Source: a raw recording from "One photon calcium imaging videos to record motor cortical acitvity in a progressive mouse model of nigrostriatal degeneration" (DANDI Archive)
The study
The authors image primary motor cortex (M1) repeatedly at several ages in MitoPark mice, which gradually lose nigrostriatal dopamine neurons, and in control mice, during a reach-to-grasp task.

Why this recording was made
It is one of many in the collection, not chosen for what it shows, and may be uneventful. It is a control (non-parkinsonian) mouse, ncb2065, at the 14-week age point, freely moving; reach times are not given. Cells are listed as layer 5 corticospinal neurons, expressing viral GCaMP6f (brighter when calcium rises as a neuron fires), seen from the side through a prism lens with a head-mounted one-photon microscope. Left: fluorescence with out-of-focus glow; any vessels look dark. Right: same field, local change from baseline (dF/F minus its 25 px blur, zeroed at each pixel's 25th percentile in the clip, -0.2% to +3.0%); active neurons flash bright, but vessel edges can also show with motion or width changes. Field-wide changes are removed there. Recorded at 20 Hz, 7 raw frames averaged per movie frame (about 0.35 s); 0 to 59.45 s, an excerpt (raw frames 4395-5591 of 24699). No motion or bleaching correction; scale not recorded; view may be rotated or mirrored.

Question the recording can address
Which spots in the field change brightness, when, and are any changes shared between spots?

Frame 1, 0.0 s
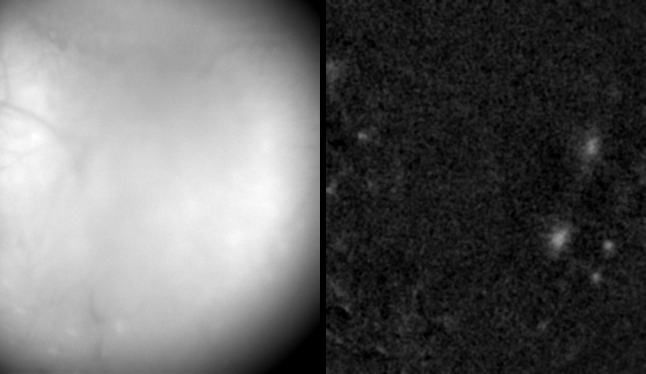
Layer 5 corticospinal neurons are the motor cortex's direct line to the spinal cord: they combine cortical, thalamic and other inputs and send spikes to circuits that help control the forelimb. Each burst of spikes opens voltage-gated calcium channels, and GCaMP6f brightens as it binds the incoming calcium, then dims over several hundred milliseconds as the calcium is cleared. Dopamine from the midbrain normally tunes the excitability and plasticity of M1. This control mouse keeps that supply, so the clip samples the healthy pattern: which cells fire, when, and whether together.

At the start only a few sources are active. Two broad, hazy ones and two small, compact ones sit above their own low baselines in the same part of the field, with a fainter one on the opposite, vessel-rich side. The compact pair are probably cell bodies or processes near focus, and the hazy pair deeper, scattered sources, perhaps with dendrites included. Most of the field is quiet, although raw fluorescence is bright almost everywhere, as expected when out-of-focus labelled tissue contributes glow. Being raised together in one frame does not show that these cells fire together; some may be decaying from spikes before the excerpt began.

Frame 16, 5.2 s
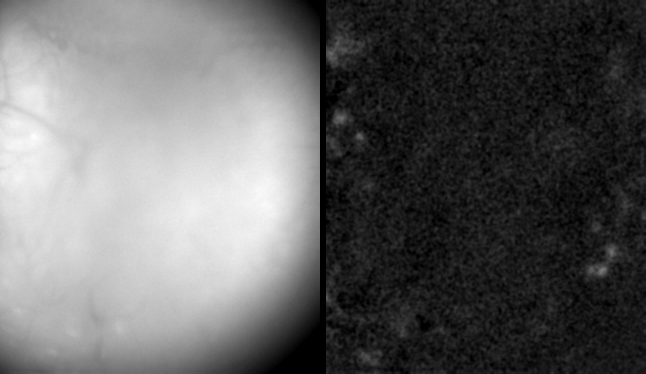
The corticospinal cells are firing in staggered bouts rather than together. The two hazy sources fade to almost nothing by about 1.7 s, supporting the earlier idea that they were decaying from spikes fired before or near the start. As they clear, one compact source brightens, peaks around 1.7-2.8 s and is still faintly raised at 5.2 s. One spike's GCaMP6f transient should be much shorter, so this cell probably fired a prolonged train, with calcium entry outpacing clearance until firing slowed.

A close neighbour becomes prominent only around 3.5 s, and at 5.2 s two weak spots lie side by side there. These may not be the second compact source seen at the start, since the positions do not quite match. The later overlap could reflect partly shared input, but different onsets argue against a single synchronous burst.

Across the field, a spot flashes near 0.7 s, and weak patches rise by 5.2 s; vessel motion could contribute to those patches.

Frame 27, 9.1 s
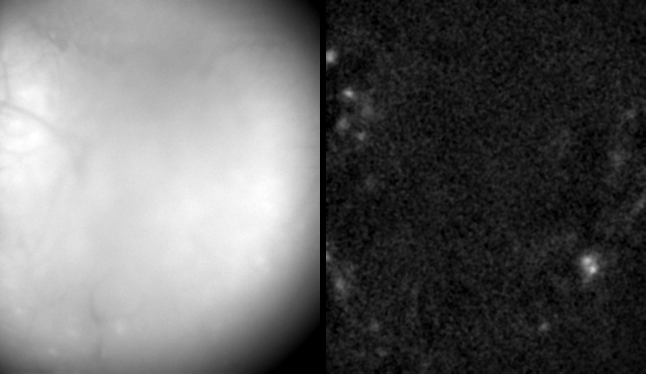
Several widely separated sources brighten almost at once, the clearest sign so far of shared recruitment. At 5.6 s, within one 0.35 s step, a compact cell below the earlier pair, a source at the edge of the vessel-rich side, another nearby and one in that side's lower corner all rise, and they are strong by 5.9 s. A common input, perhaps tied to movement, could explain this, but no behaviour is shown. The tissue hardly shifts then, so vessel motion is a poor explanation for such strong spots. The compact cell jumps, then dims over about 2 s, as expected when a brief burst ends and calcium is cleared, whereas the edge source stays bright to about 8 s and is still well raised at 9.1 s, so it probably keeps firing.

Other cells join later. A hazy source strengthens by 6.3-6.6 s and is nearly gone by 9.1 s. Beside it, a source in the earlier pair's neighbourhood peaks near 7.7 s, then gives way to two adjoining spots, probably two neighbouring cells firing in overlapping bouts. A faint streak leading from it could be a dendrite or a vessel edge. So a partly shared onset passes into staggered activity, while most of the field stays quiet.

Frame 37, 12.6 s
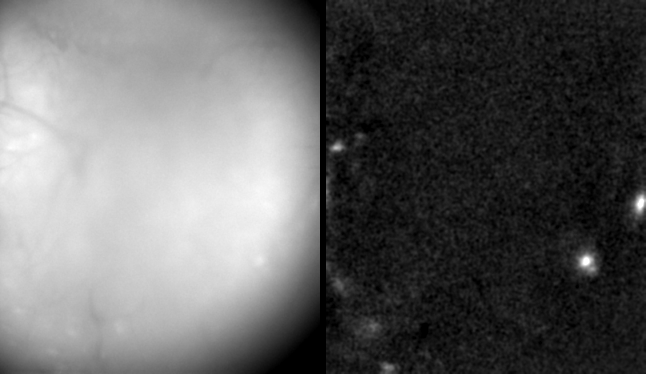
Two separated corticospinal sources now hold calcium high together, the longest joint activity so far. In the adjoining pair, one member brightens from 9.1 to about 10.1-10.8 s and stays strong to 12.6 s, while its partner remains weaker. Their changing ratio supports two cells rather than one blurred source, though two compartments of one cell remain possible. The stronger one also stands out in raw fluorescence, so its signal is not just a product of the local filtering.

A second source, at the field edge, is faint at 9.8 s, strong by 10.8 s and still high at 12.6 s. A short, faint streak ran to it at 9.1 s and may be one of its processes. The longer streak rising from the pair at 6.6-7.7 s points elsewhere, toward a source higher up that is weakly raised at 9.1-10.1 s. Both plateaus outlast a brief GCaMP6f transient, so repeated firing is probably replenishing calcium as it is cleared; shared input could drive the overlap, but the edge source climbs later.

Meanwhile, the hazy source above them fades, and several vessel-side spots dim before others appear there, so the shared activity is selective.

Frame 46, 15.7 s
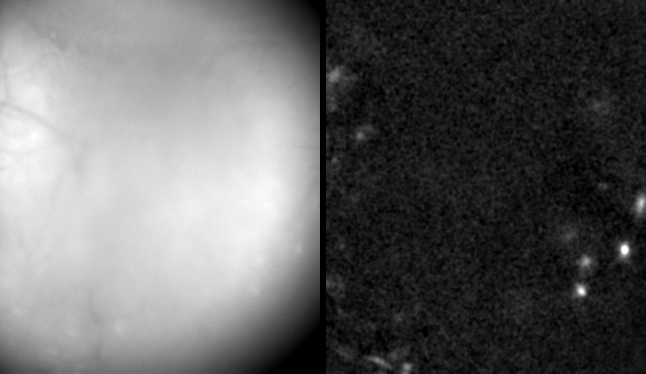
Activity is passing from one set of corticospinal cells to another, with overlap. The stronger member of the adjoining pair holds its plateau until about 13.6 s, then sinks over roughly 2 s. The edge source also weakens, but more slowly. This graded fall is longer than the decay after a single spike, so firing probably tapered off while clearance caught up. Their separate declines suggest that each cell's firing ends on its own schedule, even if some input was shared.

As they fade, a compact cell between them appears at 14.7 s and is strong by 15.4 s, when it is also faintly visible in raw fluorescence. Another, just below the pair, emerges at 15.4 s and brightens by 15.7 s. It lies well away from the cell that burst near 5.6-5.9 s and was silent then, so a new cell has been recruited. Successive inputs, perhaps linked to changing movement, could produce this sequence, as could local inhibition, but neither is measured here.

A weak hazy source beside the pair persists from 13.3 s. Curved streaks in the corner of the vessel-rich side may be vessel edges, but off-axis blur also stretches cells along this curve near the field's corners, so firing is possible there.

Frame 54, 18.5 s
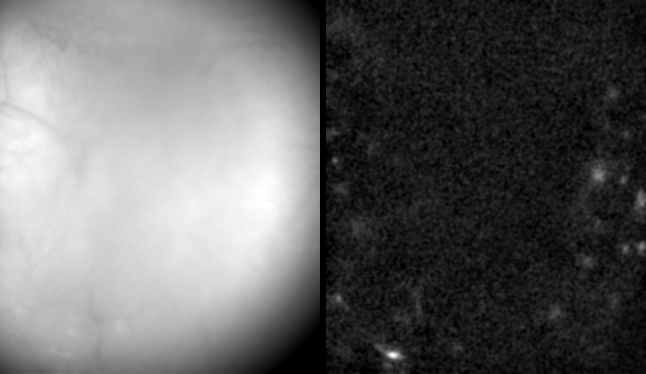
The two newly recruited corticospinal cells end their bouts, and activity moves to weaker, scattered neighbours. Both compact cells stay bright to 16.1 s and have clearly dimmed by 16.8 s. The lower one is almost gone by 17.5 s, while the other remains faintly raised at 18.5 s. They started 0.7 s apart but dim together, which allows partly shared drive. The slower tail probably reflects a few further spikes, though cells also differ in calcium buffering and GCaMP6f level.

During this fall, a source farther up the same side appears at 16.4 s, and a hazier one by the vessels follows at 16.8 s, as the first peaks. The vessel-side source fades within about 0.7 s, the other more gradually. Their unequal starts make a single brief common input less likely.

By 18.2-18.5 s another hazy, probably deeper source strengthens above the old group, and a small spot appears beside the fading compact cell. On the vessel-rich side an elongated source builds steadily from 16.8 s to intense by 18.5 s with a raw counterpart. The tissue barely shifts meanwhile, so sustained firing explains it better than vessel motion; its shape may owe much to off-axis blur.

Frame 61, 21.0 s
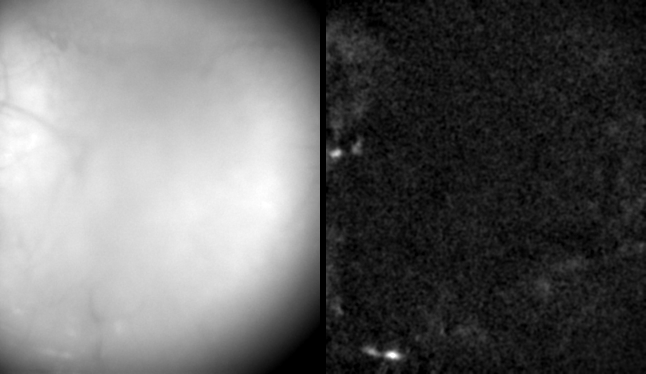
The corticospinal group opposite the vessel-rich side falls quiet. Its hazy source stays strong to about 19.2 s, then drains away by 20.6 s, while the smaller neighbours and edge spots fade over much the same period. Raw fluorescence across the whole field also falls by more than 1% from 19 to 20 s, so the quieting may extend to the blurred glow of deeper cells and processes, although a focus or blood-volume change could do the same. The staggered loss of the spots themselves fits firing that stops cell by cell, with calcium pumped out and stored faster than it enters.

Signal now concentrates among the vessels. The elongated source persists throughout and gains an adjoining spot by 19.6 s, as expected of sustained firing with a second cell or compartment joining. Farther up that side, a compact source appears by 20.3 s and peaks near 20.6 s; its neighbour emerges then and is the stronger by 21.0 s. Two cells firing in sequence would do this. The tissue shifts too little to produce spots this strong, though some of the diffuse patches above them, and weak ones elsewhere at 21.0 s, could be movement or blurred deeper activity.

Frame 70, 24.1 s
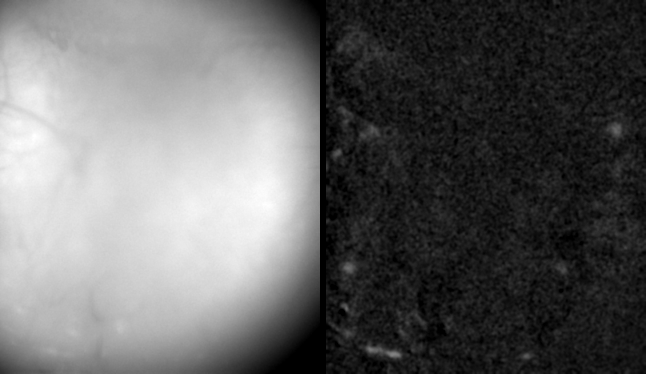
Corticospinal firing returns briefly on the side opposite the vessels. Two adjoining spots, just visible at 21.0 s, are clear by 21.3 s. One compact source dominates by 22.0 s and then fades over roughly 2 s, as expected when a short burst ends and calcium is cleared. Raw fluorescence rises across the whole field over the same interval and peaks at 22.0 s, so blurred activity beyond the distinct cells may also be increasing.

On the vessel-rich side, the compact source seen at 21.0 s is gone by 21.7 s, flashes in the same place at 22.7 s, more strongly by 23.1 s, and dims again by 24.1 s. That repeat supports separate bursts from one cell rather than a passing tissue shift. A source above it lights at 21.7-22.0 s, while the first is silent. In the elongated pair, the stronger member changes before both weaken after 23.1 s, favouring two cells or compartments with separate calcium signals.

Opposite the vessels, one source appears at 23.4 s and a distant one at 23.8 s, so they do not share an onset. Streaks now trace visible vessels as the tissue shifts sideways, so motion may contribute to the weak signals at 23.8-24.1 s.

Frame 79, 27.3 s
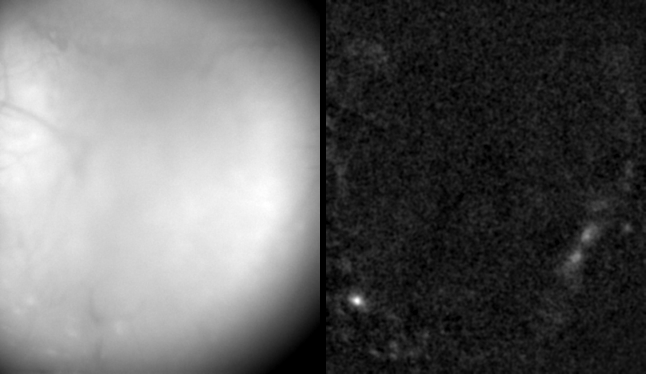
Corticospinal activity returns opposite the vessels as a staggered chain of neighbours. An edge source and an adjacent hazy one appear at 24.5 s; the edge source peaks near 25.2 s, then declines over about 2 s. The haze extends along a diagonal by 25.9 s, and two compact sources stand out at 26.2 s. The lower one strengthens at 26.6 s, and by 27.3 s another shines just above it. Spikes spread through a dendrite in milliseconds, so these delays favour several cells recruited in turn, probably with partly shared input, though blurred dendrites may add to the haze.

On the vessel side, the compact source weakens by 25.9 s and rebounds at 26.2-26.6 s, consistent with renewed firing. A different neighbour emerges at 26.6 s and is intense by 27.3 s, as the first fades. The paired dark and bright vessel edges at 24.5 s vanish by 25.2 s, showing brief tissue motion. Two spots of the elongated pair outlast it, so motion alone does not explain that pair.

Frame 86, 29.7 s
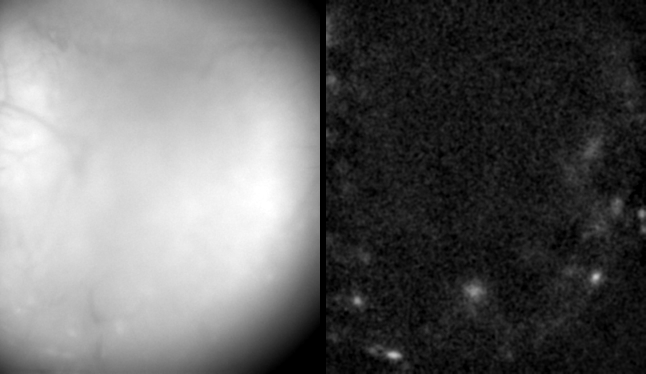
The corticospinal diagonal chain shuts down, and after a brief lull a different, wider set of cells is recruited. The two compact members stay bright to 27.6 s, then the lower fades first, leaving only haze by 28.7 s. Their unequal decline again suggests separate cells whose firing stops at different times.

From 29.0 s a broad source, probably a deeper, out-of-focus cell, brightens steadily in the previously quiet middle of the field. An edge source joins at 29.4 s, and by 29.7 s it has a weak neighbour, while a compact cell flares and hazy patches strengthen farther up. Raw fluorescence jumps by about 1% across the whole field at 29.4 s. These closely spaced changes could reflect partly shared input, with blurred deeper tissue taking part, but the individual onsets are not synchronous, and focus or blood volume could also alter the raw glow.

Among the vessels, the intense compact cell dips at 28.0 s, recovers by 28.3-28.7 s and then fades, consistent with two bursts. The elongated source reignites at 28.3 s and stays raised while that cell dims and the spot above it peaks near 29.0 s and fades. Those divergent courses are hard to explain by one tissue shift.

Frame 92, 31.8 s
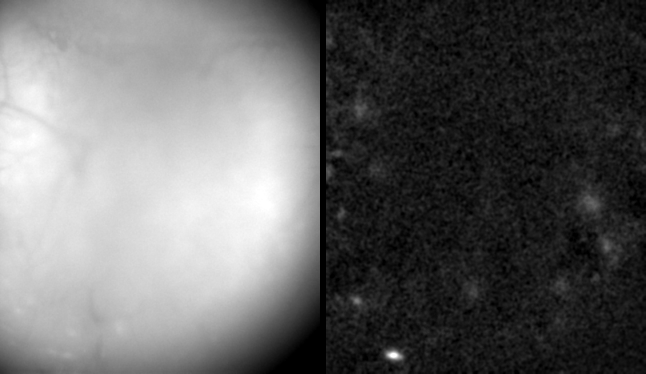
The brief, widespread recruitment collapses, and corticospinal firing narrows to one strongly active cell among the vessels before weaker neighbours opposite join. The edge sources are nearly gone by 30.1 s. The compact cell holds until then and falls over roughly a second, while the broad mid-field source drains along a similar course but stays faintly raised. Their overlapping declines fit partly shared drive ending, with calcium then being cleared.

Meanwhile the elongated source strengthens by 30.4 s and stays intense to 31.8 s as its adjoining spot fades, so spikes are probably replenishing its calcium. The compact vessel-side cell above it sinks by 30.4-30.8 s, rebounds by 31.5 s and dims again. Those opposite courses favour independent firing, although vessel-edge streaks near 30.4 s mean motion may deepen the dip.

Opposite the vessels, diffuse haze gives way to a broad source from 31.1 s, and another appears beside it by 31.8 s. These are probably deeper cells recruited in turn; the dark patch next to them may partly reflect background subtraction, so it is not evidence of inhibition.

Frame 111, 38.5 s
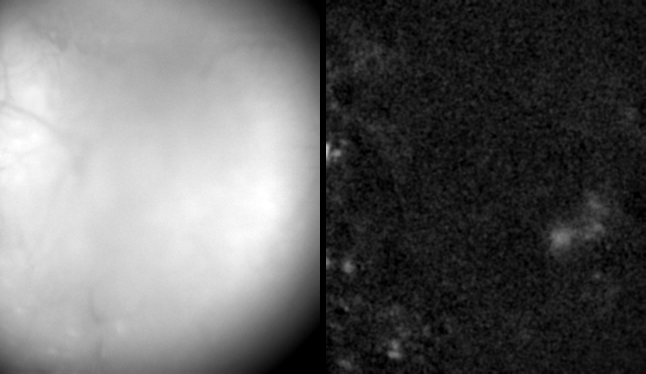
Corticospinal firing opposite the vessels concentrates in one cell, passes to a neighbour and, after a near lull, reappears in a broader group. The second source of the 31.8 s pair sharpens into an intense compact spot by 32.9 s, so it is probably near focus. It lies where the first strong cell fired at 1.4-2.8 s, so probably the same cell has returned. It dims in place over the next 3.5 s, too slowly for one spike's transient, suggesting that firing tapered off.

A compact cell below it, the one that flared at 29.7 s, jumps up within one step at 35.0 s and outlasts it, fading through 38.5 s. The hazy band above at 35.0 s may be deeper cells or blurred dendrites. From 38.1 s a broad source, only weakly raised at 32.9 s, returns with two hazy neighbours, perhaps sharing input.

The elongated vessel-side source weakens by 33.9 s and partly recovers. At the vessel-side edge, a source where a cell flashed at 21.0 and 23.1 s ignites at 37.1 s, and others above it join by 37.4-37.8 s. They rise before the tissue shift that causes the mottling at 38.1 s and are far too strong to be produced by it, so a clustered burst is likely.

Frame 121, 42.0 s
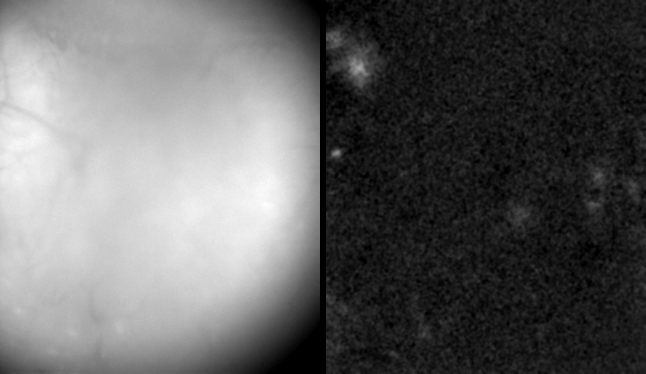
Corticospinal firing opposite the vessels winds down, and the strongest calcium signals move to the vessel-rich side. The broad source of 38.5 s fades into a weak band by 39.5 s while its neighbours form a faint chain. Only one weak spot persists there from 40.2 to 41.3 s, so firing probably stops cell by cell as calcium is cleared.

At the vessel-side edge, a compact source is almost absent at 40.2 s, intense one step later at 40.6 s and through 41.3 s, and much dimmer by 42.0 s. This fast rise and slower fall fit a brief, strong burst in one near-focus cell. It lies where a spot ignited at 37.1 s and now flashes without neighbouring streaks, so the same cell has probably fired again.

A hazy source farther up that side is weak from 40.2 s, then swells by 42.0 s, probably a deeper cell or several. Mid-field haze and spots opposite also appear by then; shared input is possible, but the compact cell is already declining. The streak and spots lower down near 39.5-40.9 s may partly reflect tissue motion.

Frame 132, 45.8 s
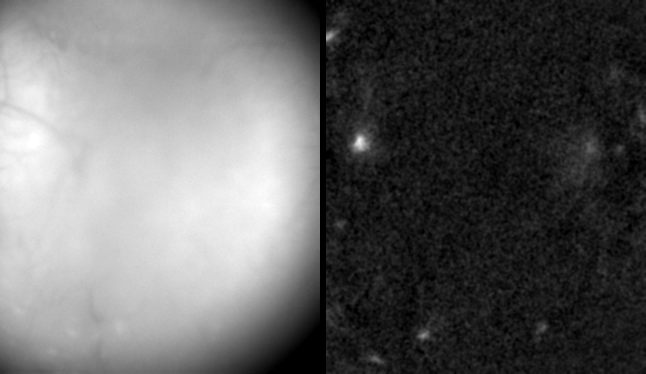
Corticospinal firing spreads through a cluster opposite the vessels, subsides, and then gives way to a strong burst in one vessel-side cell. Two sources in the cluster strengthen by 42.7 s, as a compact cell well below them, in the place of the cell that burst at 5.6 s, fires from 42.3 s. By 43.4 s several small neighbours form a chain while the lower of the two sources fades, and most are weak by 44.1 s. Close but unequal onsets again suggest partly shared input, with each cell's firing ending separately.

The vessel-side hazy source shrinks to a narrower patch with a brighter lower end by 43.0-43.4 s, then drains, favouring several overlapping cells over one deep cell.

Two compact sources, one lower on that side and one nearer the bottom of the field, are bright by 44.8 s and dim from 45.5 s. By 45.8 s an intense cell has appeared where almost nothing was visible 0.7 s earlier, with a matching raw brightening, so strong calcium entry is likelier than a vessel-edge artefact. The faint streak leading from it could be a dendrite. Opposite, diffuse haze rises too, perhaps from deeper cells; one coincidence does not establish common drive.

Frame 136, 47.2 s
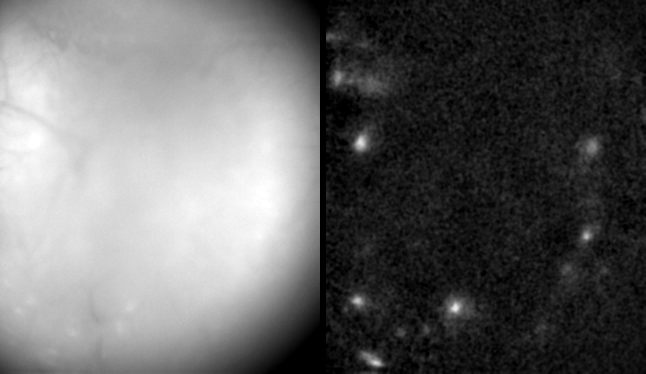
Two well-separated corticospinal cells toward the bottom of the field, one on the vessel side and one nearer the middle, start bursts within the same 0.35 s. Both are absent at 46.5 s, visible at 46.9 s and stronger at 47.2 s, and an elongated source in the vessel-side corner strengthens with them. Shared input is plausible, though the vessel-side member fired for about five seconds from 26.6 s with the other silent, so they are not a tightly coupled pair and this match could be chance. Both have compact raw counterparts, so they are probably near focus. Raw fluorescence rises about 1% across the whole field from 45 to 47 s, so blurred deeper activity, or a focus or blood-volume change, accompanies them.

The intense vessel-side cell holds its signal to 46.9 s and only then dims slightly, so repeated firing probably kept replenishing its calcium. Opposite the vessels, the haze of 45.8 s gives way to a source that peaks near 46.5 s and weakens by 47.2 s. A compact cell below it appears at 46.5 s and remains bright as that source fades, again favouring staggered recruitment.

Patches above the intense cell sharpen abruptly at 47.2 s; the dark area beneath may partly reflect background subtraction.

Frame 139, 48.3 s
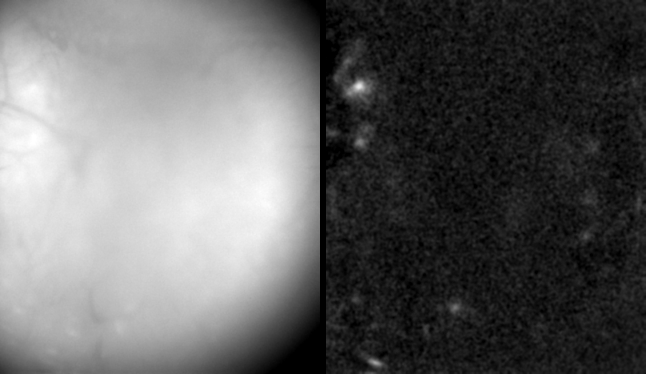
Several corticospinal bouts end over the same second, in widely separated parts of the field. The two lower cells that started together also dim together from 47.6 s, leaving one almost gone and the one nearer the middle faintly raised by 48.3 s. A short burst followed by calcium clearance would do this. The two sources opposite the vessels fade over the same period, and raw fluorescence falls by more than 1% across the whole field between 47.2 and 48.6 s. An input common to many cells may therefore be ending, although similar GCaMP6f decay makes all declines look alike and blood volume or focus could change the raw glow.

The intense vessel-side cell falls more gradually, and a hazy extension beside it becomes relatively clearer, perhaps a dendrite or an overlapping neighbour. Above it, haze gives way to two weak spots, then a new source jumps up within 0.35 s at 48.3 s. The curved streak and dark areas appearing with it mark a small tissue shift, but one far too small to produce so strong a spot, so a burst is the likelier cause.

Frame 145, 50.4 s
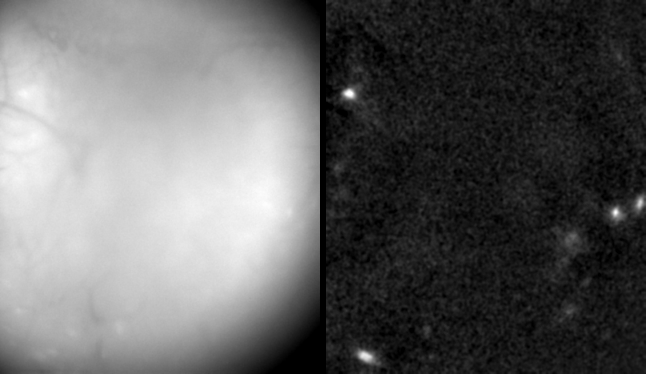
Corticospinal recruitment returns opposite the vessels as the last bouts finish elsewhere. An edge source, in the place of the one that held calcium high at 10.8-12.6 s, is faint at 48.6 s. A compact cell beside it is clear by 49.3 s, and both strengthen toward 50.4 s, so firing probably adds calcium faster than it is cleared. A hazy source below them builds from 49.0 s, with another weak one by 50.4 s, again suggesting partly shared drive with unequal onsets. A different haze farther up that side comes and goes meanwhile.

The vessel-side source that jumped at 48.3 s stays bright after its streak vanishes, then decays over about a second, as a burst should. At 50.4 s an intense source appears beside its former position, exactly where one of the two weak spots of 47.6 s lay, so this is a separate neighbour rather than the first cell displaced.

The intense cell lower on that side fades to near baseline by 49.7 s and does not rebound, and its hazy extension is lost too. In the corner below, an elongated source flares at 50.0-50.4 s beside, not on, the one active at 47-48 s. Their separation far exceeds any tissue shift, so a neighbouring cell or compartment has probably taken over.

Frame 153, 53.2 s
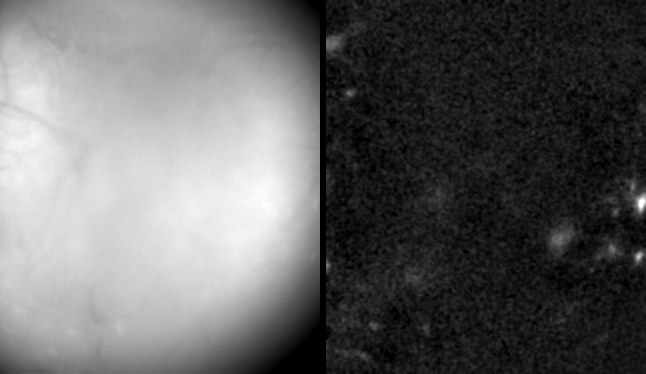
Corticospinal firing leaves the vessel side and concentrates in the cluster opposite, where members now take divergent courses. The edge source keeps strengthening to 53.2 s, so repeated spikes are probably adding calcium faster than it is cleared. The compact cell beside it dims gradually from 50.7 s, keeping over half its signal at 51.4 s and about a third by 53.2 s, so they probably share some input but not a common stop.

A second edge source lower down emerges at 51.0-51.4 s and builds gradually, joined by a hazier neighbour at 52.8 s. The hazy source of 50.4 s drains by about 51.8 s; a broader one jumps up at 53.2 s, slightly displaced, so it is probably another deep cell, though renewed firing with blur is possible.

On the vessel side, the intense source stays strong to about 51.4 s and then decays in place, so it is firing rather than vessel motion. The corner's elongated source fades sooner. A patch and streak at the edge farther up brighten at 53.2 s without a measurable tissue shift, so another cell may be starting there.

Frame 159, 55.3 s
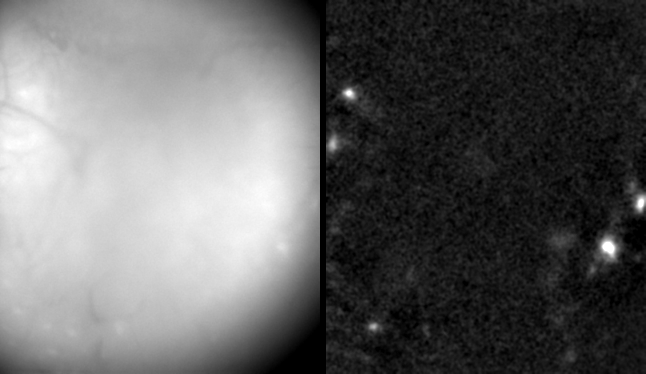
Corticospinal activity in the cluster opposite the vessels shifts onto one cell, which fires strongly as most neighbours quieten. The hazier neighbour from 52.8 s climbs steadily from 53.5 s to an intense, compact source by 54.9-55.3 s, with a clear raw counterpart, so it is probably a near-focus cell whose blur earlier reflected weak signal. It stands where cells fired at 1.4-2.8 and 32.9 s, so this is probably its third strong bout. The two-second climb suggests sustained or accelerating firing rather than one spike. Faint processes extend from opposite sides of it by 54.9 s. The upper one is probably a dendrite filling with calcium, visible in this side view; the lower ends on the spot of a neighbour that fired by itself near 3.5 s, so it may be that cell weakly active.

Around it, the broad source peaks near 53.5-53.9 s and drains, the lower edge source nearly disappears, and the upper edge source stays bright. These opposite courses again favour cell-specific firing.

On the vessel side, a compact cell reignites at 54.9 s and is intense by 55.3 s, while a lower one strengthens from 54.6 s and an edge source joins. Partly shared drive is possible, but their onsets differ slightly.

